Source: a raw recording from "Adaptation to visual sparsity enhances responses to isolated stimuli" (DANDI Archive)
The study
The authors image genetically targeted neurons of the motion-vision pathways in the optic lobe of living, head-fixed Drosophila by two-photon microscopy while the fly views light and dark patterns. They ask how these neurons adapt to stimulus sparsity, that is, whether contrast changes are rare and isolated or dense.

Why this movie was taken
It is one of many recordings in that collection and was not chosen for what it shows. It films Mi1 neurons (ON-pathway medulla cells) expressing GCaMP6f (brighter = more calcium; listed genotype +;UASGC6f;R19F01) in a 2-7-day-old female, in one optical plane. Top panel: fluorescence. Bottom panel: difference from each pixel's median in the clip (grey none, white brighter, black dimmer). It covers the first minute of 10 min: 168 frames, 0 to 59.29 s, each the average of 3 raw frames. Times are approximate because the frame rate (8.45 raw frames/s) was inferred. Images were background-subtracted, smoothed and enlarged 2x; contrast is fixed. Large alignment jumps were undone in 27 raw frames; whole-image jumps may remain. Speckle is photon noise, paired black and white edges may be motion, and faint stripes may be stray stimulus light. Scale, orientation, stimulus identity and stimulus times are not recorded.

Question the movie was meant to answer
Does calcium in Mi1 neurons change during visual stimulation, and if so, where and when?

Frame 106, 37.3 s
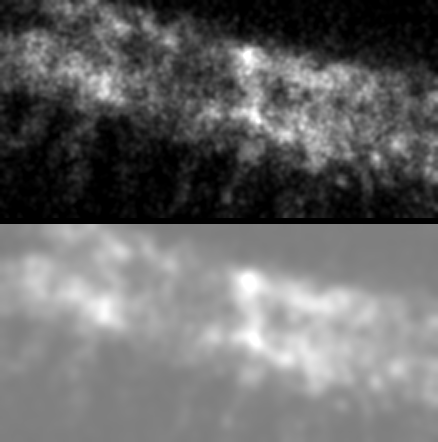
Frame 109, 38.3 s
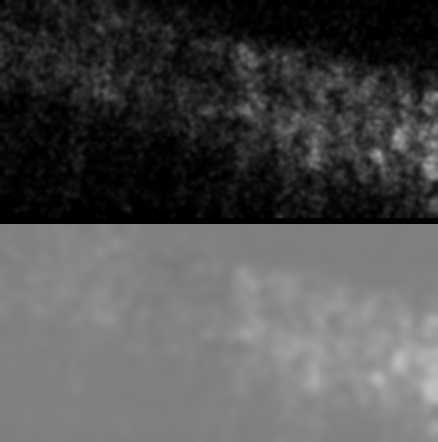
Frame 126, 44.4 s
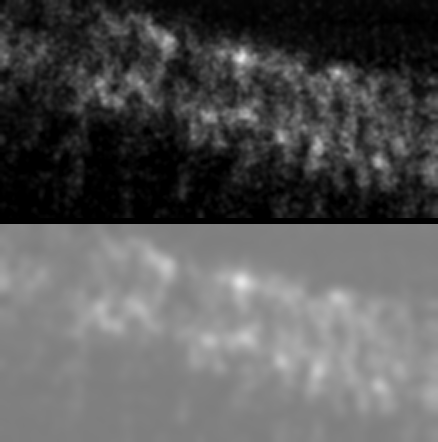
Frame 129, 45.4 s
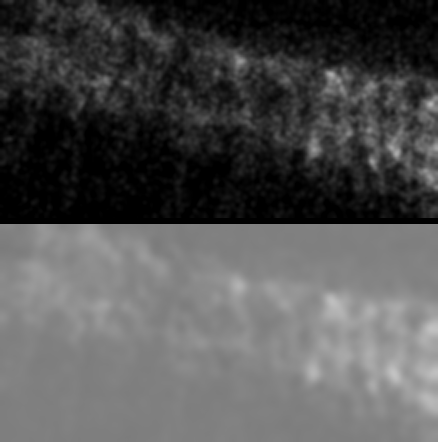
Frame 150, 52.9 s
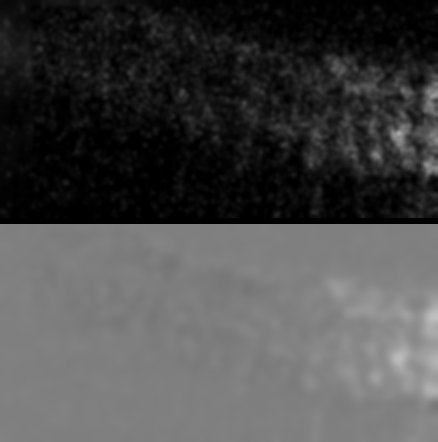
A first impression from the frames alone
The column at the edge of an active region is brighter than the columns inside it. At 37.3 s the edge column is about the brightest structure in the active half, at both margins, beside dimmer columns. At 56.4 s it again stands out, and at 27.7 s it is the last bright remnant. Later timing may explain 27.7 and 56.4 s, but it is less obviously enough at 37.3 s, where the edge and much of the active side are rising together. From other work, early visual neurons have antagonistic surrounds. A column at a light-dark border would lose part of its surround inhibition and respond more than columns deep in the bright region, like a Mach band. That is inference: a later or stronger local stimulus, or denser labelling, could look the same.

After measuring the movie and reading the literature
Bright edge column mostly reflects labelling and timing
In a fly's visual brain, a column at the border of an active patch looks extra bright in some frames, but in 3 of 3 events it was no brighter than its close neighbours once its usual brightness and timing were allowed for; a second fly gave a different answer, so a weaker effect stays open.

Two tests the idea needs cannot be run: the stimulus is unrecorded, so edges cannot be placed or compared with stationary ones, and surround inhibition was not manipulated. The mechanism is untested. One test that could be run came out partly against my reading: in a second fly, rec_16123677, columns where a front stops exceed near neighbours in 2 of 2 events (1.27 and 1.36, ranges above 1), although the same columns read 1.19 in an event without that stop and an alignment jump falls on one peak.

Mi1 cells repeat once per visual column. The first reader saw a bright column at the border of an active half and proposed a Mach-band effect. The appearance is real at frames 106, 159-160 and 78-79: single-frame excess over near columns is 1.16, 1.43 at frame 160 and 1.46 at frame 79.

Much of it is ordinary. Bin x=124 is already 1.24 times its near interior in the transients shared by the whole band. Activity also sweeps: at 56 s the border is reached last, so it peaks while others fade; at 37 s it peaks before the columns at x>=156 and is dimmer than the interior, 0.80, by the next frame. Normalised to the shared transients, the border's own peak is 0.95, 1.00 and 1.06 of its near neighbours: no excess in 3 of 3 events. After alignment to own peak none appears. Removing clipped pixels gives 0.99, 1.01 and 1.05.

Not everything agrees. Against columns further inside, the border is 1.21, 1.14 and 1.30, above 1 in 2 of 3 events, and at 56 s one border bin ranks first of 13. At 56 s the response climbs along the front's path to a plateau several columns wide. That is a broad gradient rather than a rim; stimulus layout, speed or a wide surround could each give it. The seven shared transients scatter from 0.79 to 1.47 without any border, so small effects are beyond this clip.

Averaging three raw frames (0.36 s) cannot create a column, but it turns timing differences into brightness differences and blurs frames 104-106. The one-minute excerpt leaves only three events in one fly.

The nearest paper opened, PMC13211874, images Mi1 and discusses centre-surround organisation. The source abstract does not mention borders; its full text was not found. I conclude only that, in this recording, a one-column border excess is not supported.

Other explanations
1. One-column Mach-band rim. For: look of single frames; rec_16123677 stopping events. Against: 0 of 3 events here above near neighbours; no-border scatter equally wide. About 0.07.
2. Wider release from surround inhibition, or growing response along the front's path. For: far-interior ratios, plateau, second fly. Against: the gradient may be stimulus layout or speed; 37 s of the second fly is raised without a stop. About 0.08.
3. Stronger local stimulus at the border: stimulus unknown, cannot be excluded. About 0.05.
4. Motion or averaging as main cause: 1-2 px shifts and blurred frames 104-106, but the same column appears in three events after registration. About 0.02.
5. Display clipping: cannot raise the edge; removing clipped pixels changes little. Below 0.01.

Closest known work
PMC13211874 (opened, passages) is nearest: two-photon GCaMP6f imaging of Mi1; full-field light gives a transient then a plateau; silencing C2 raises the peak and delays the filter without altering the spatial receptive field; its discussion says C2 may help make centre-surround organisation of lamina and medulla neurons, citing earlier work. Same cell and indicator; it differs in using noise bars and flashes, and the passages read show no border profile. PMC8371135 (opened, passages): centre-surround in Tm9, another cell type. PMC7069908 (review, opened, passages): Mi1 is band-pass and decays after a peak, fitting the fading behind the front. PMC5435463 (not opened). Left as new: nothing established; only an untested gradient toward the end of a front.

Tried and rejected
Vertical and band-perpendicular profiles; outer and inner layer strips (inner x=116 is high at 25 s, 4.8, and 37 s, 4.4, but x=164 is higher, 5.3 and 4.9); peak/shared maps showed no distinct bright rim. Raw own-peak ratio is 1.09 at 37 s, 1.16 at 56 s and 1.39 at 53 s, when the front passes through; at 44 s it is 0.85. My first report used only near neighbours and called the second fly a weak hint; the far-interior and second-fly tests made me lower my confidence.

